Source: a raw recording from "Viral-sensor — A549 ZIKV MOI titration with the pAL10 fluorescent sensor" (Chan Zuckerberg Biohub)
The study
Live A549 human lung adenocarcinoma cells carrying a fluorescent Zika-virus sensor were imaged over time on a Dragonfly confocal. One uninfected well was filmed alongside wells given Zika virus at MOI 0.2, 1 and 5, with 16 fields per condition.

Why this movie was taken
It is one field of the uninfected control, the reference for the infected wells; no virus was added. Left: confocal fluorescence, white = pAL10 (GFP readout). From general knowledge, not the record, such sensors are anchored in the endoplasmic reticulum and move into the nucleus once the viral protease cuts them. Right: label-free reconstructed phase of the same field, one plane. 100 frames, 30 min apart, 0 to 49.5 h after the first frame; 0.412 µm per pixel. Fluorescence is a projection that may not span the full cell depth, reduced in size and shown with gamma 0.7 and fixed contrast; the brightest parts can saturate. Bleaching, drift and focus are not corrected. Fields of one well can overlap, so they are not independent replicates. The recording was not chosen for its content and may be uneventful.

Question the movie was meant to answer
Without virus, where is the sensor signal within the cells, and do its distribution or brightness, or the cells themselves, change over about two days?

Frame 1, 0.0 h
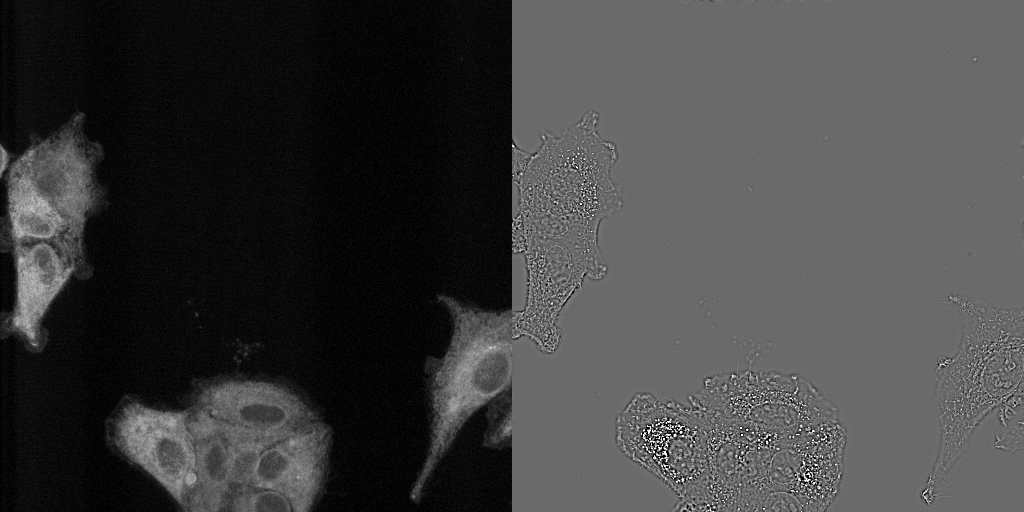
These A549 lung carcinoma cells carry pAL10, a reporter probably held on the endoplasmic reticulum (ER) membrane until a flavivirus protease cuts it and frees a GFP-bearing fragment to enter the nucleus. No virus was added here, so the well tests how stable the uncut sensor is: whether it stays out of the nucleus for two days while the cells crawl, grow and divide, and whether host proteases or expression changes alone mimic a positive signal.

At the start the sensor is in its uncleaved pattern. It fills the cytoplasm as a fine mesh, thins toward the spread cell margins and rims several nuclei, as expected for ER continuous with the nuclear envelope. Nuclei are dimmer than the cytoplasm around them; their residual haze may be sensor above and below them, collected in the projection. Brightness differs between neighbours, probably through unequal expression or cell thickness.

The cells are sparse, adherent and spread, in small islands with much open substrate. Ruffled edges and a long tapered tail on one cell suggest motility. Phase shows dense granules beside some nuclei, perhaps lipid droplets or other vesicles. Faint fluorescent specks outside the lower island may be membrane left by a migrating cell. No cell is visibly rounded for mitosis or dying.

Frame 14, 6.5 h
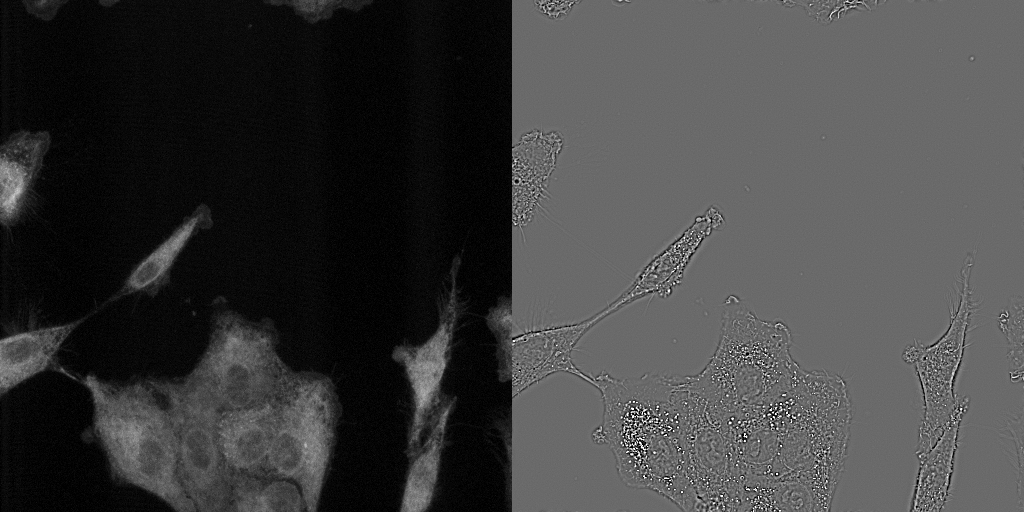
The right-hand cell divides, the first division in this field. It is spread around a clear, sensor-poor nucleus at 2.5 h; by 3.0 h it has contracted amid retraction fibres and the nuclear outline is gone, as expected if the nuclear envelope breaks down; by 3.5 h two small, compact cells lie in its place. They separate and elongate by 4.0 h, and by 5.0 h the lower daughter shows a rimmed nucleus dimmer than its ER, so division leaves no lasting nuclear sensor there. Chromosomes are unlabelled. The upper daughter brightens as it becomes compact near 5.5 h, then dims as it elongates again, so thickness probably explains this better than new expression.

The left group is scattering. A small cell emerges beside its neighbours at 2 to 3 h, pushes out a lamella, and by 6.5 h has pulled away, still joined to a neighbour by a thin tether. Fine fibres along withdrawn edges are probably retraction fibres, left where adhesions outlast actomyosin contraction. That neighbour has reached the lower island with a thin process by 4.5 h and keeps contact.

The lower island stays cohesive, probably through cell-cell junctions, while one edge cell advances a broad protrusion over most of the earlier specks. No death is visible.

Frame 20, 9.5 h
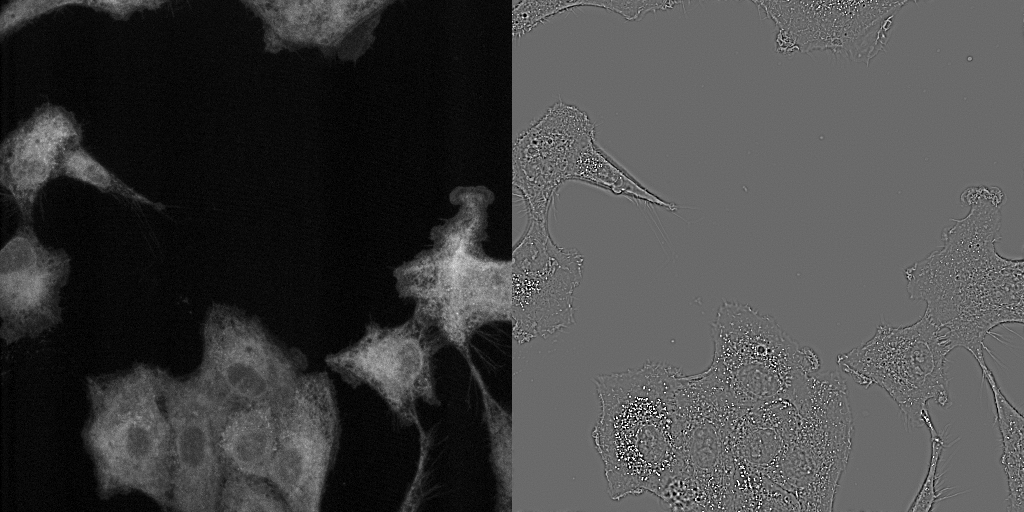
The uninfected cells keep changing shape and contacts without sustained nuclear accumulation of the sensor. The small scattered cell loses its tether by 7.0 h and contracts into a compact, knobbly body, re-spreads at 7.5 h, contracts again at 8.0 to 8.5 h, then elongates and meets another cell by 9.5 h. Its surface knobs are probably blebs driven by cortical actomyosin. Recovery without division argues against both mitosis and apoptosis. Its bright centre while compact is probably thickness, since nucleus and ER overlap in projection, so it should not be read as cleavage.

On the right, one cell withdraws its long tail and, by 8.0 h, contacts a neighbour spreading into view. As it flattens, its nucleus resolves again as dimmer than the ER.

The island stays cohesive. Its uppermost cell shows a round, sensor-free vacuole at 9.0 h, perhaps a macropinosome, that is smaller by 9.5 h. In the leftmost cell, granules have spread from one side to encircle the nucleus.

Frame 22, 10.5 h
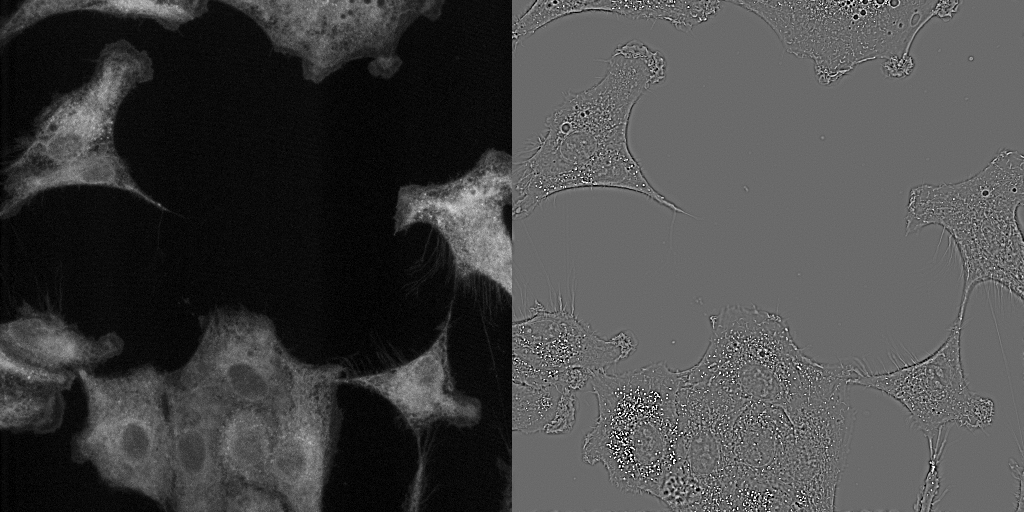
Uninfected cells keep pulling apart and making new contacts, and the sensor stays excluded from the nuclei that can be resolved. On the right, the larger cell moves away from its smaller neighbour. Their broad contact narrows by 10.0 h and is a single taut tether by 10.5 h, with retraction fibres fringing the withdrawn edge. The smaller cell has meanwhile attached to the island by a tapered process. By 10.5 h the island's edge cell is drawn out toward it, suggesting tension across an adhesive contact, while a ruffled lobe extends on the small cell's far side.

On the left, the lower cell loses its stretched link to the upper pair between 10.0 and 10.5 h and shifts toward the island, trailing fibres. The previously compact cell spreads beside its partner, and both nuclei now resolve as dimmer than cytoplasm, supporting thickness over cleavage.

The upper cell spreads and contains several round, sensor-free vacuoles, whose origin is unclear. No division or death is visible.

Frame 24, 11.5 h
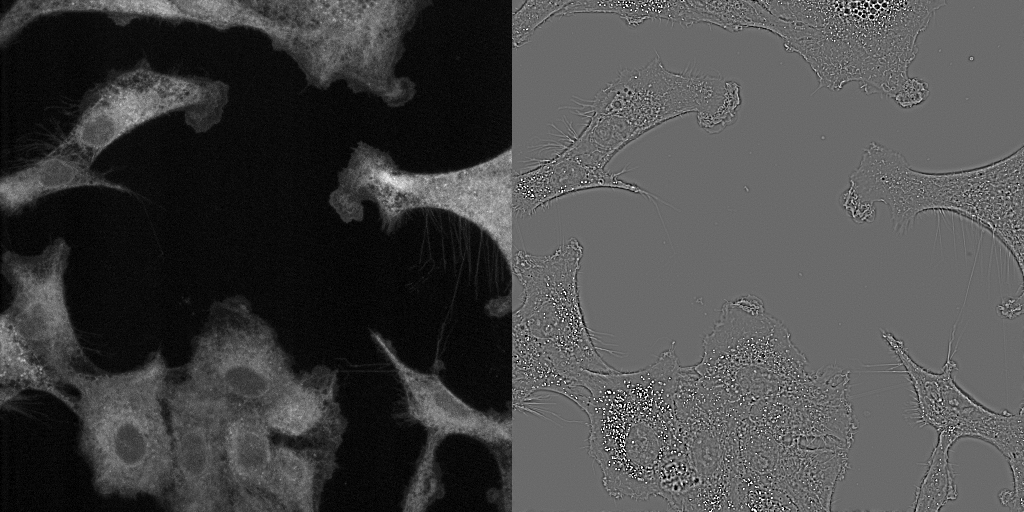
An island edge cell divides, and its rounding probably helps break the adhesion to the small right-hand cell. At 10.5 h it was drawn out toward that neighbour around an outlined nucleus. By 11.0 h it has shrunk back inside a fringe of retraction fibres, an irregular, sensor-free core replaces the nucleus, and the contact has parted. By 11.5 h two compact bodies lie on either side of a dark cleft. Chromosomes are unlabelled, but this order fits envelope breakdown, ER exclusion from chromosomes and spindle, then cytokinesis. The upper daughter is much brighter, perhaps because it is thicker or took more of the sensor. The small cell has elongated along a new axis, and only a few fine threads still span the gap.

The larger right-hand cell's tether thins to fine strands as the cell advances away, spreading a broad lamella in front. The intense sensor just behind that lamella is probably ER crowded into a thicker neck. The upper-left pair is stretching apart, its leading cell polarised with a ruffled front and fibres along the trailing side. The lower-left cell sends a lobe up into open substrate.

The uppermost cell now shows a tight cluster of round vesicles in phase, identity unknown. Resolvable interphase nuclei remain dimmer than the ER. No death is visible.

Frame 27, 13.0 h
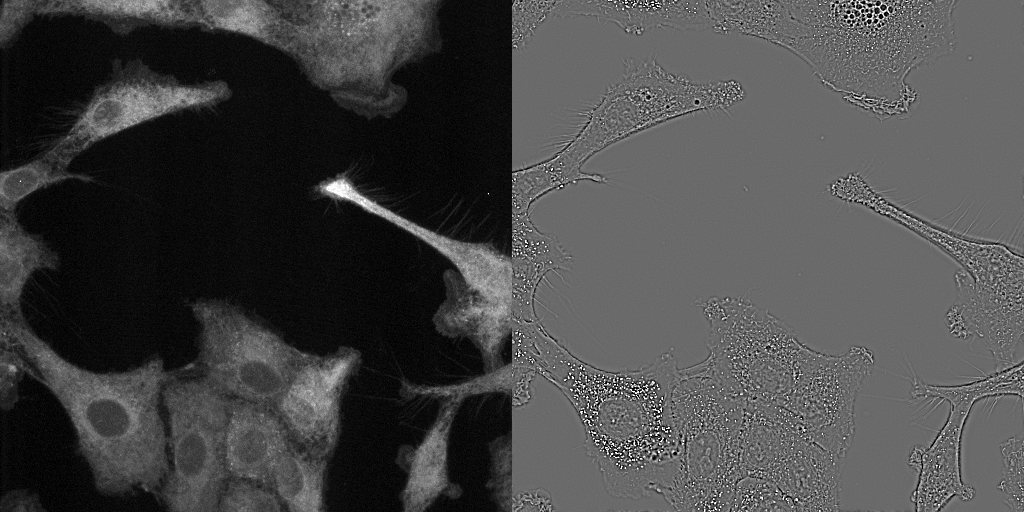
The larger right-hand cell reverses its polarity. The lamella it was advancing shrinks between 12.0 and 12.5 h and by 13.0 h has collapsed into a narrow stalk, with retraction fibres along the withdrawn side. Over the same period a ruffled lobe grows from its opposite flank, toward the smaller cell, and by 13.0 h the two appear to touch again. Probably Rac-driven actin assembly shifted to the new front while myosin contracted the old one. The sensor's intense signal at the stalk tip is best explained by ER packed into a thickened remnant; it contains no nucleus, so it cannot report cleavage.

The smaller cell withdraws its pointed process, but fine threads still reach the island. There, both daughters of the divided edge cell show rimmed nuclei dimmer than their ER by 12.0 h and spread to narrow the cleft between them, so envelope reassembly leaves no lasting nuclear sensor. The brighter daughter points toward those threads.

On the left, the lower cell's lobe withdraws, and it touches the upper pair again by 13.0 h. The granule-rich island cell stretches toward it, its nucleus clearly sensor-poor. No new division or death is visible.

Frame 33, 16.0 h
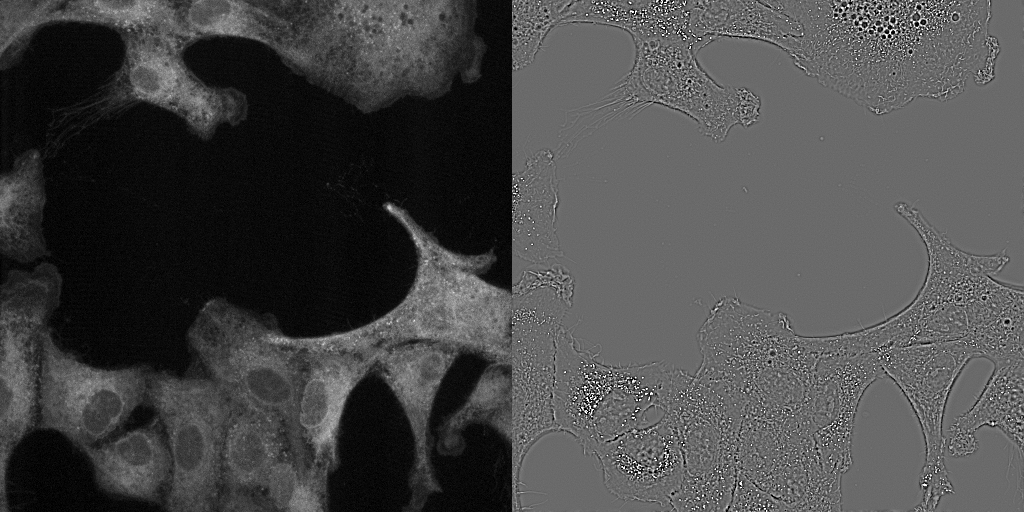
The granule-rich island cell has probably divided, the third division in this field. Its nucleus looks mottled at 14.0 h, the cell is compact and held by thin processes at 14.5 h, and two cells sharing its granules stand in its place at 15.0 h. Chromosomes are unlabelled, so mitosis is inferred. By 16.0 h both daughters have re-spread and their nuclei are again dimmer than the ER, suggesting that nuclear envelopes re-formed and that division did not leave sensor in the nuclei.

The larger right-hand cell withdraws its stalk by 13.5 h, leaving retraction fibres, and the intense tip signal vanishes with it, supporting packed ER. It reaches the island by 14.0 h, overlaps it, and then forms a bridge whose smooth concave edge suggests tension. A slender cell below extends up and joins its underside by 15.5 h.

The upper-left cell loses its neighbour by 14.5 h, then reverses polarity by 16.0 h, trailing fibres. The uppermost cell's vesicles are now more widely scattered.

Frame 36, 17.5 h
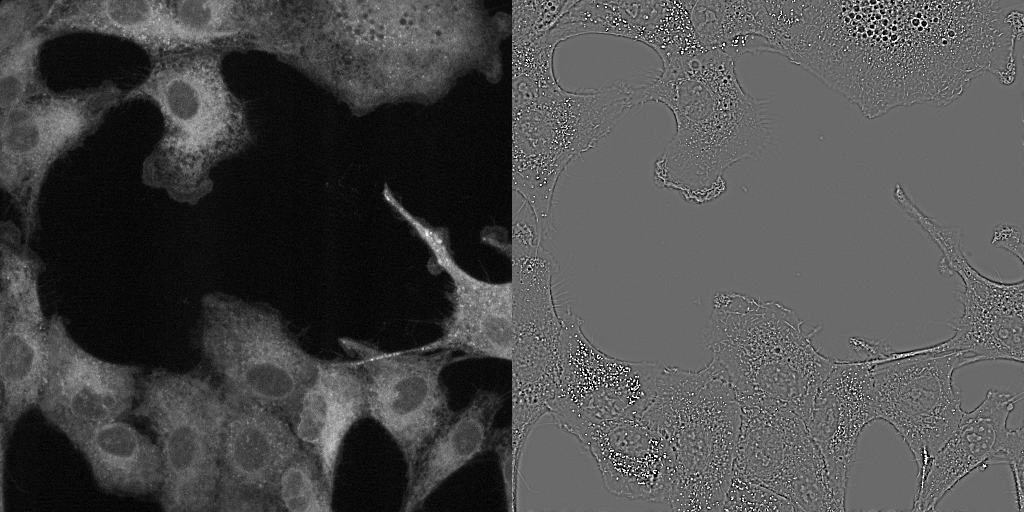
Contacts between these uninfected cells keep re-forming and thinning while the sensor stays out of the nuclei. The cell at the left margin extends a ruffle-tipped process toward the upper cell, roughly along its retraction fibres, and meets it by 17.5 h. The fibres may have guided it, though chance contact is possible. Its broad border with the cell below meanwhile thins to a narrow link.

The upper cell turns again: its ruffled front is replaced by a flank lobe at 17.0 h, which is a broad lamella by 17.5 h, with fibres left on the old side. The sensor mesh is sparse in the lamella, as expected where actin spreads ahead of ER.

The larger right-hand cell pulls back, drawing its bridge into a taut cord and its upper process into a bright, thin stalk, probably by myosin contraction. The slender cell below spreads into the island, its nucleus clearly sensor-poor. One post-division daughter has a bright patch over its nucleus, perhaps folded ER, not diffuse nuclear filling. No new division or death is visible.

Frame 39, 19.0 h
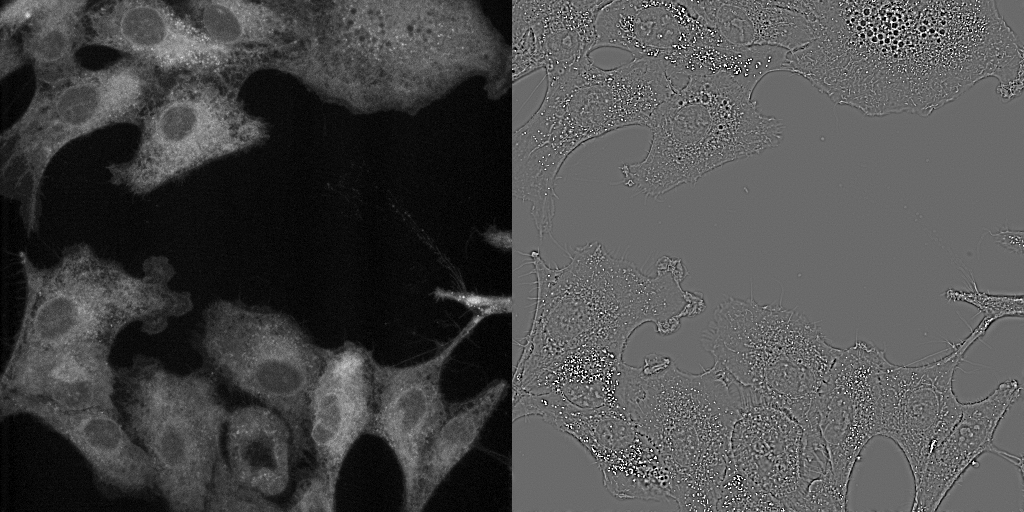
An uninfected island cell has probably entered mitosis. At 18.5 h it was spread, with an outlined nucleus; by 19.0 h it is rounded, drawn back from its neighbours, and its sensor forms a ring around an irregular core darker than neighbouring interphase nuclei. Mitotic ER is normally excluded from chromosomes and spindle, so nuclear envelope breakdown is likely, although chromosomes are unlabelled. Sensor exclusion from this core is the opposite of the expected cleavage signal.

The larger right-hand cell moves largely out of view. Its stalk retracts mainly after 18.5 h, leaving a beaded fluorescent trail, which supports the earlier idea that specks are membrane left by migrating cells. A taut process still links the remaining stub to the island.

At the left, the lower cell parts from the one above by 18.5 h and advances a ruffled lamella that breaks into lobes by 19.0 h. The upper cell loses its ruffled front but broadens contact with neighbours, closing much of the gap. Interphase nuclei that can be resolved stay sensor-poor.

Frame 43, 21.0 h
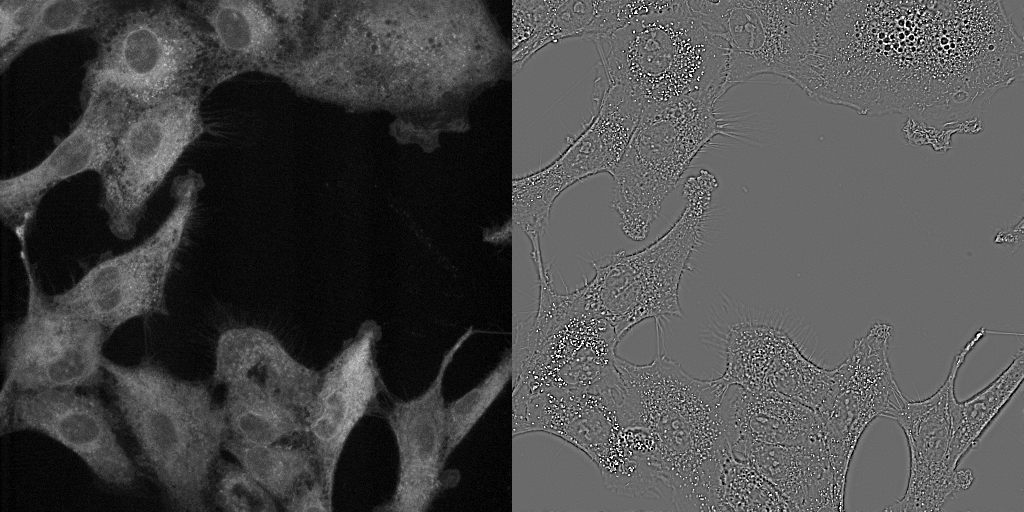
The rounded island cell has divided, which supports mitosis at 19.0 h. By 19.5 h two small cells separated by a dark gap replace it, and by 20.5 h the upper daughter clearly shows a nucleus dimmer than its ER, as does the lower by 21.0 h, so the sensor stays excluded after the envelopes probably re-form. Two more island cells probably enter mitosis. One at the field's lower edge shows a bright sensor ring around a dark core at 20.5 and 21.0 h. The cell just above the daughters was spread with an oval nucleus at 20.5 h; by 21.0 h it has drawn back, leaving retraction fibres, and an irregular, sensor-free core replaces the nucleus. Chromosomes are unlabelled, so vacuoles remain possible.

On the left, the upper cell's lobe, briefly holding bright specks of unclear nature at 19.5 h, is withdrawn by 20.0 h. Its opposite front then collapses into fibres as a new lobe grows downward. The lower cell turns its lamella upward into a narrow process approaching that lobe, without contact. From 20.0 h a tether links the left-margin cell to a granule-rich cell behind the lower one. The large vacuolated cell ruffles at 21.0 h.

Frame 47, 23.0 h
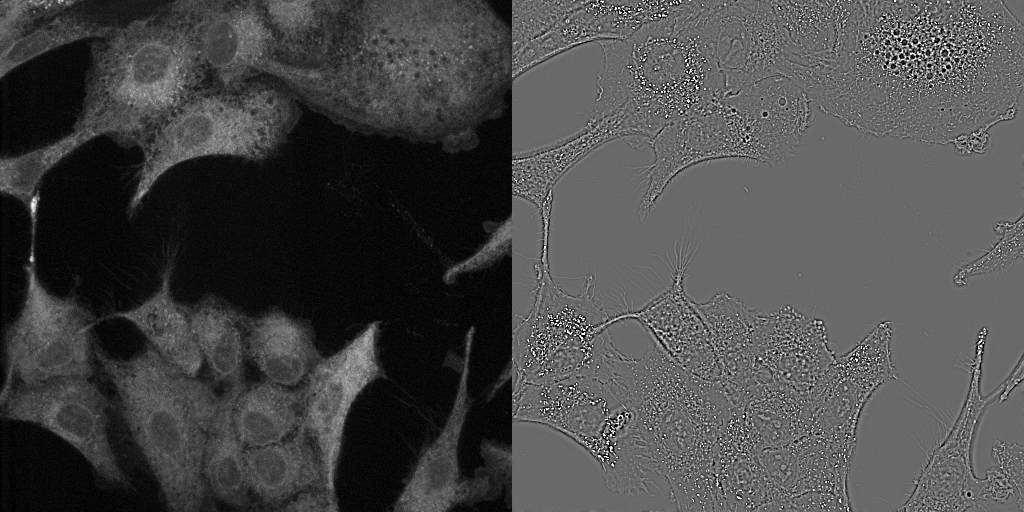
The upper island cell completes division, so its sensor-free core at 21.0 h was mitotic rather than vacuolar. The cell is compact at 21.5 h amid dense retraction fibres; by 22.0 h two small cells replace it, and by 22.5 h each shows a nucleus dimmer than its ER. The lower-edge cell loses its dark core by 21.5 h, when a compact body appears there, and this shows a sensor-poor nucleus by 22.0 h; it is probably one daughter, its sister lying along the field edge. Probable envelope breakdown and reassembly has again left no lasting nuclear signal.

Nearby, the lower left cell loses its upward process by 21.5 h while spreading a lobe toward the island, then regrows a tapered process by 22.5 h. By 23.0 h the process has collapsed into fibres, the cell has contracted beside one daughter, and small dark patches replace its nuclear outline, so it is probably entering mitosis rather than only reversing. The upper cell withdraws its downward lobe and ruffles on the opposite side, ending polarised toward the vacuolated cell with a trailing tail.

The intense beads on the left-margin cell's tether contain no nucleus and probably mark packed ER membrane.

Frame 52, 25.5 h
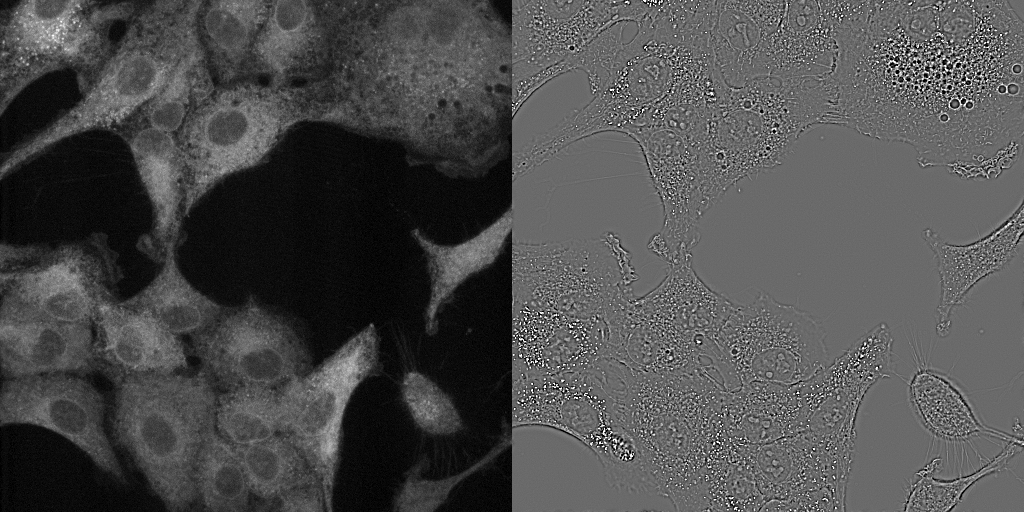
Two cells facing each other across the open gap have probably divided. The contracted lower left cell is replaced by two compact bodies at 23.5 h; both are bright while compact, and by 25.5 h both show rimmed nuclei dimmer than their ER. One of them slides left along the island edge and ruffles there. The left-margin cell snaps free of its tether and by 23.5 h has recoiled as a rounded body beside the upper granule-ringed cell, leaving parallel retraction fibres. By 24.0 h a small sphere and a second body occupy that place; the sphere sends a ruffled lobe into open substrate at 24.5 h, and two nuclei dimmer than the surrounding ER lie there by 25.5 h. No sensor-free core was seen, but the sequence fits division.

The gap between groups closes from both sides. An island cell raises a process at 24.5 h, which joins the polarised upper cell's tail at 25.0 h; by 25.5 h the bridge has shortened and meets the new lobe.

At lower right, a spread cell contracts between 24.5 and 25.5 h, losing its nuclear outline and radiating fibres, probably in mitotic rounding, though simple detachment is possible. The vacuolated cell gains larger sensor-free vacuoles as its edge ruffles, perhaps macropinosomes. Resolvable nuclei stay sensor-poor.

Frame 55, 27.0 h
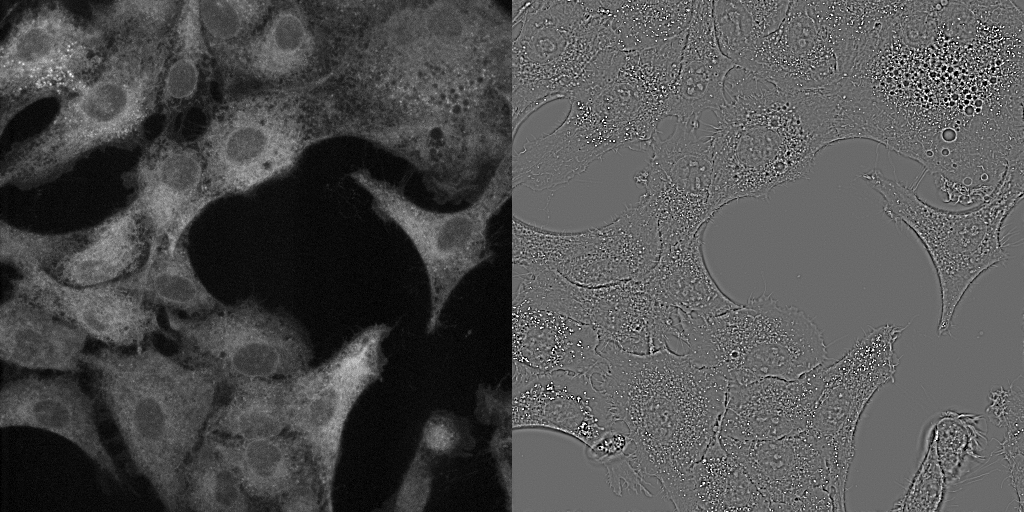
The probable daughters of the former left-margin cell separate, which supports the inferred division. Their small nuclei, nearly touching at 25.5 h, are about a cell length apart by 27.0 h, with ER-containing strands crossing the gaps between them. The lower one becomes the core of the bridge to the island. Its tail broadens against the island cell, then narrows to a bright point at 27.0 h, while another island cell ruffles upward and settles beside it, helping close the gap.

The polarised upper cell ruffles at 26.0 h; a round, sensor-free vacuole lies near that edge at 26.5 h and is smaller by 27.0 h. This order fits macropinocytosis, though no fluid tracer was used.

The contracted lower-right cell is a sphere about 18 µm across at 26.0 h, but only about 14 µm at 26.5 h. That is roughly half the volume, as expected if it divided and one daughter lies hidden, though focus could contribute. By 27.0 h the body is irregular and overlaps a neighbour, so two daughters cannot yet be told apart. Its compact bright signal is probably thickness.

The right-hand cell spreads into view toward the vacuolated cell. Its nucleus, like the other resolvable ones, is sensor-poor.

